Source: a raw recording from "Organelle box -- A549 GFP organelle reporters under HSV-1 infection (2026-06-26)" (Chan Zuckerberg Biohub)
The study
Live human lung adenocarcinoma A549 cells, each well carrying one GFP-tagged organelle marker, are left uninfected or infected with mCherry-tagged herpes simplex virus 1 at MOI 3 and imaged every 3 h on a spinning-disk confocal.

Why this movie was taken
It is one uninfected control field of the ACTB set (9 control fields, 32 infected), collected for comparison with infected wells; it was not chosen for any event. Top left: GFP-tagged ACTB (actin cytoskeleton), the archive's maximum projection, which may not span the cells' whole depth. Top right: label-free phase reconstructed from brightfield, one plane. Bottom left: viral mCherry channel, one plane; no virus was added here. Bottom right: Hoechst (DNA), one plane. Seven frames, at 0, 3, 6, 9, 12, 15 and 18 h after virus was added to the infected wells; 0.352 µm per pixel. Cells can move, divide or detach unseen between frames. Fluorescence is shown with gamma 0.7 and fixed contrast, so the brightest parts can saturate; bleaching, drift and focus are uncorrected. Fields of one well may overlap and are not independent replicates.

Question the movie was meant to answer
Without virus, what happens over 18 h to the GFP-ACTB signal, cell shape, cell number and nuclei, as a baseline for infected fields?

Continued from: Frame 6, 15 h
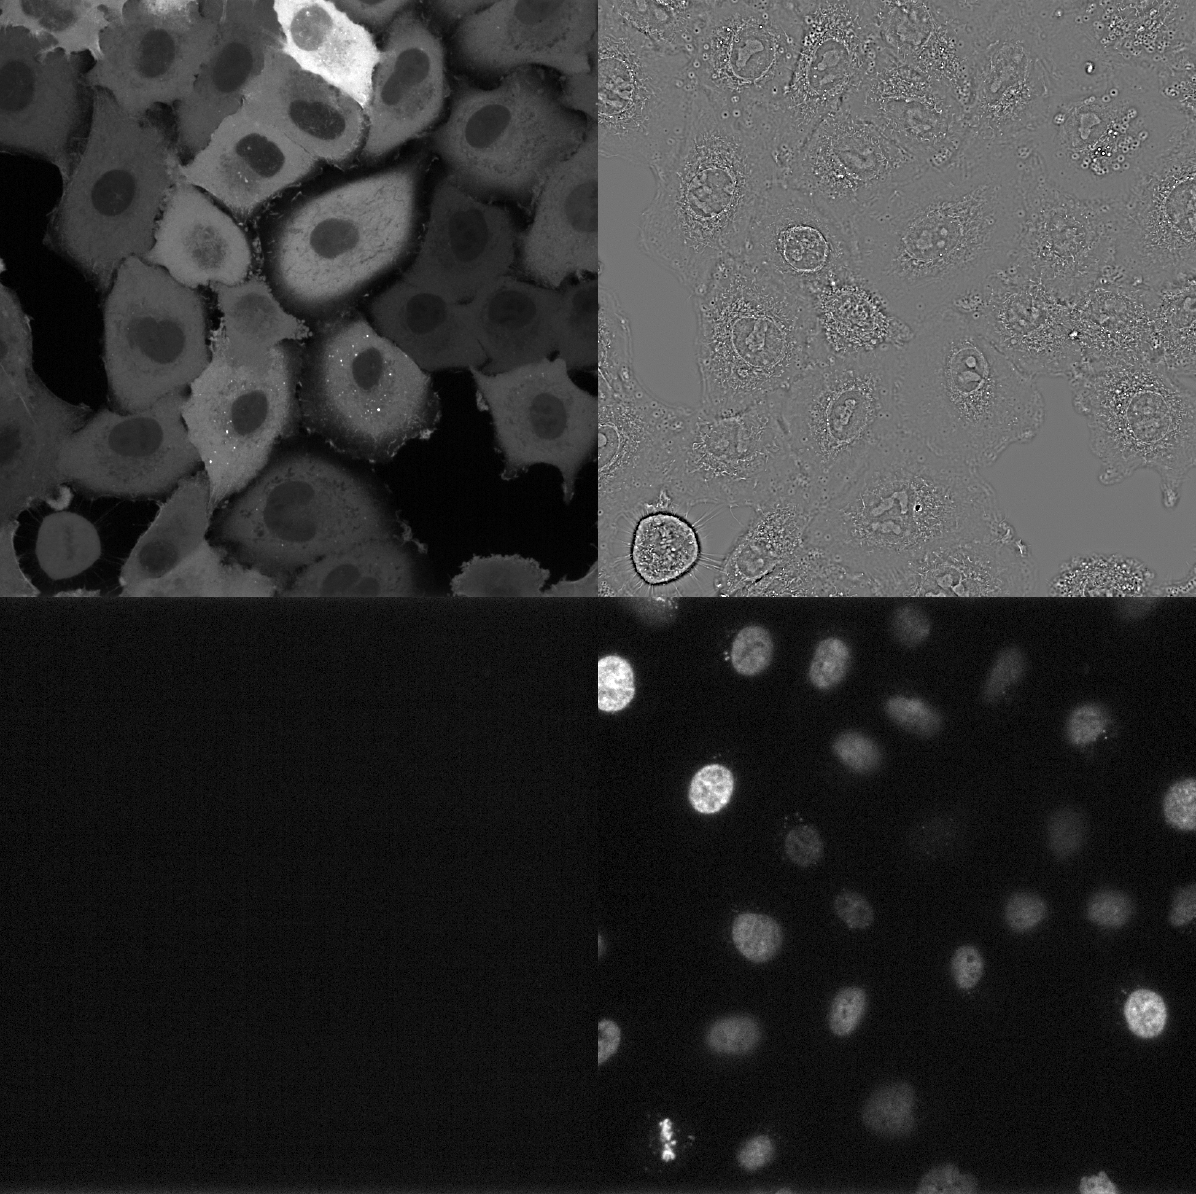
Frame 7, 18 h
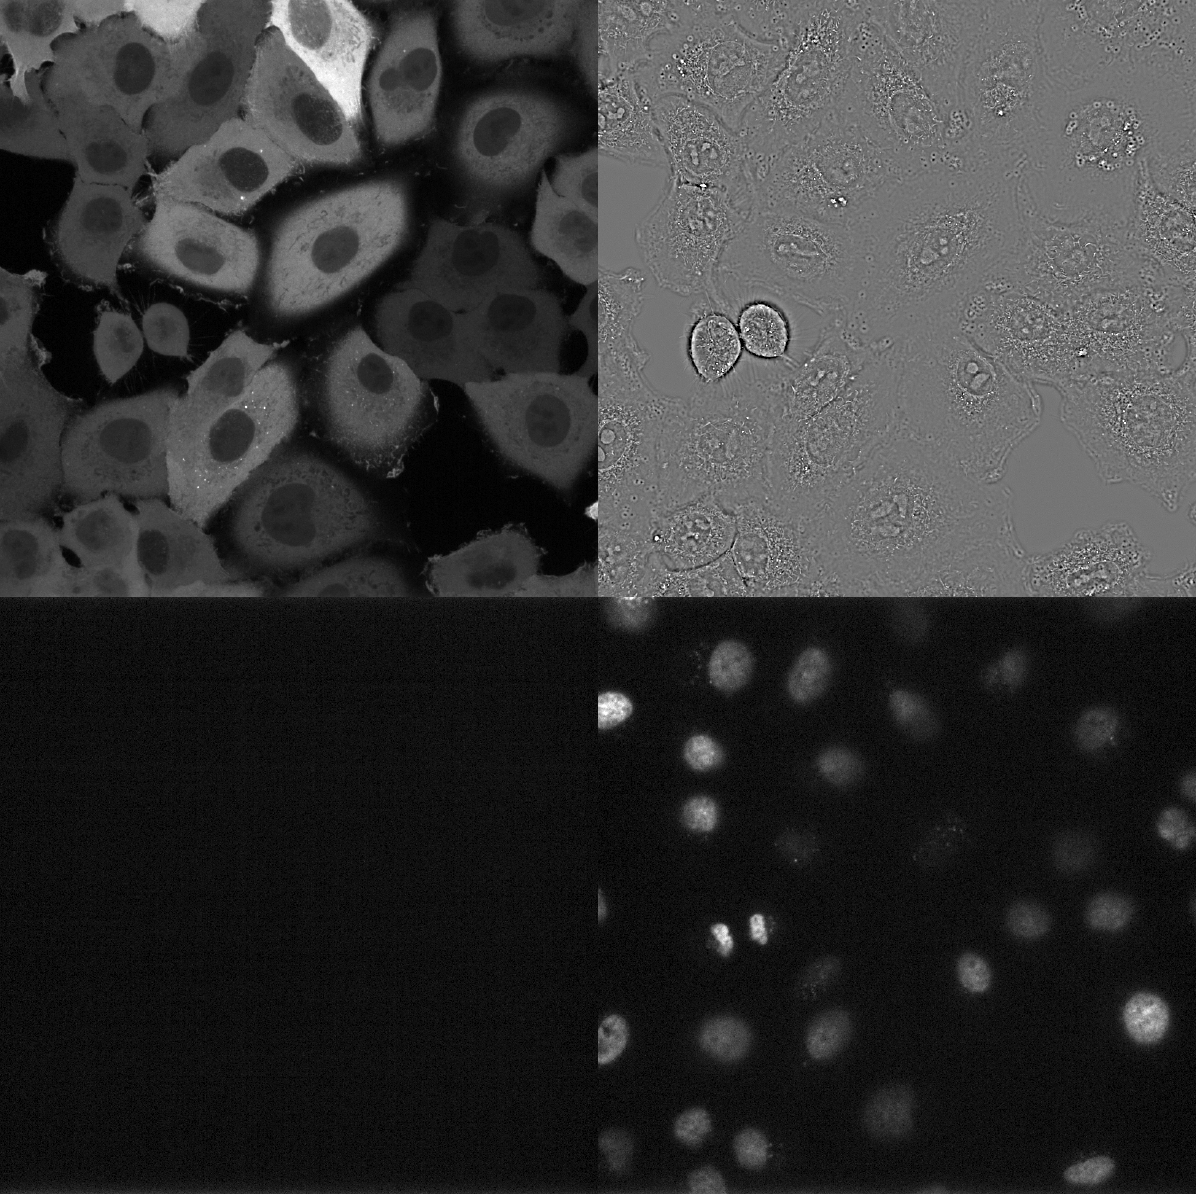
Proliferation continues to the last frame. On the left, the flat cell with an indented nucleus has rounded and split within 3 h into two phase-dense daughters. Their condensed Hoechst masses lie about 13 µm apart, fitting telophase, and retraction fibres still cross the vacated substrate. The bright-nucleus cell above them has probably divided too, leaving two flat cells with smaller nuclei about 22 µm apart. At the right edge, one large bright nucleus has given way to two smaller ones in compact cells, probably another division. The 15 h metaphase cell is gone; a compact cell with a small nucleus on its old footprint is probably one daughter, but its sister cannot be assigned.

The two weak-Hoechst cells have flattened, and GFP-ACTB is now clearly depleted from their nuclei, as expected from thinner overlying cytoplasm, completed export or both. Puncta have faded in the right-hand central daughter but persist in its sister, so they are not progressive. The tailed cell has broadened again.

Over 18 h without virus, cells kept dividing, GFP-ACTB stayed mostly diffuse with little change in typical brightness, and rounding or retraction was usually reversible. Lobed nuclei also occurred, so none of these features alone indicates infection.

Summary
These A549 cells turn actin between a soluble pool and filaments, and redirect it as they crawl, spread and divide. At 0 h they form a loose patch of flat cells with GFP-ACTB diffuse in the cytoplasm and depleted from nuclei. Division then recurs: a pair in telophase at 3 h, an anaphase cell at 6 h, another in late anaphase or telophase at 9 h, rounded cells cut by the frame edge at 12 h, a metaphase cell at 15 h and a telophase pair at 18 h, plus several divisions inferred between frames. Dividing cells round up but keep retraction fibres on their old footprint. The 3 h daughters had respread with actin-rich margins by 6 h, and the 9 h pair had probably flattened by 12 h. Interphase cells also push out and largely withdraw ruffles (9 to 12 h) and retract then broaden (6 to 9 h and 12 to 18 h). The GFP-bright area grows from roughly 45% to 80% of the field, probably through division, spreading and some cells moving in.

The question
The movie answers it partly. Without virus, GFP-ACTB stays mostly diffuse and nucleus-poor, with passing edge enrichment and some puncta, and its median brightness over cells hardly changes. Cells round mainly for mitosis; interphase retraction is usually reversed. Visible nuclei rise from about 22 to about 35, including edge-cut ones; about a dozen divisions are seen or inferred, but movement into view also contributes. Most nuclei stay smooth ovals, a few are lobed, and mitotic chromatin is condensed. I see no clear death, but detachment between frames would be missed. In one infected field (C4) the GFP-bright area instead fell by nearly half, many cells had rounded by 6 h, and Hoechst lay at the nuclear rim by 12 h; persistent rounding and rimmed Hoechst are absent here. Total actin and fine filaments cannot be judged from this projection, and one field cannot give the well's growth rate.

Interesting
1. Nuclei change shape without virus. Two neighbouring cells have multilobed nuclei at 0 h; the upper one enlarges without visible division but stays cleft, a horseshoe in the GFP-ACTB shadow from 3 to 15 h and still notched at 18 h. Near the top, a probable daughter of the 6 h anaphase, whose plates were joined by a faint Hoechst chain, has an elongated nucleus at 9 h that narrows at its waist by 12 to 15 h and is two-lobed at 18 h. Faulty mitosis could explain both. The shapes are fairly sure; the lineage is probable and the cause is not shown. Faster imaging with a lamin marker and DNA quantification would test it.

2. Weak, speckled Hoechst persists in two large central cells, and the probable daughters of one share it at 15 h. High dye efflux, perhaps through ABCG2, could be inherited; A549 cultures contain a Hoechst-low, ABCG2-high side population of about 6% [PMC6000669]. Low focus could also contribute. Confidence is moderate. An ABCG2 inhibitor and z-stacks would separate these.

3. A cell at upper right holds round vesicles in phase, scattered through its cytoplasm up to 12 h and packed close around its nucleus at 15 to 18 h. They could be lipid droplets, lamellar bodies or vacuoles. The cell can be followed with fair confidence and the clustering is fairly clear; the vesicle type is unknown. BODIPY and LysoTracker could distinguish them.

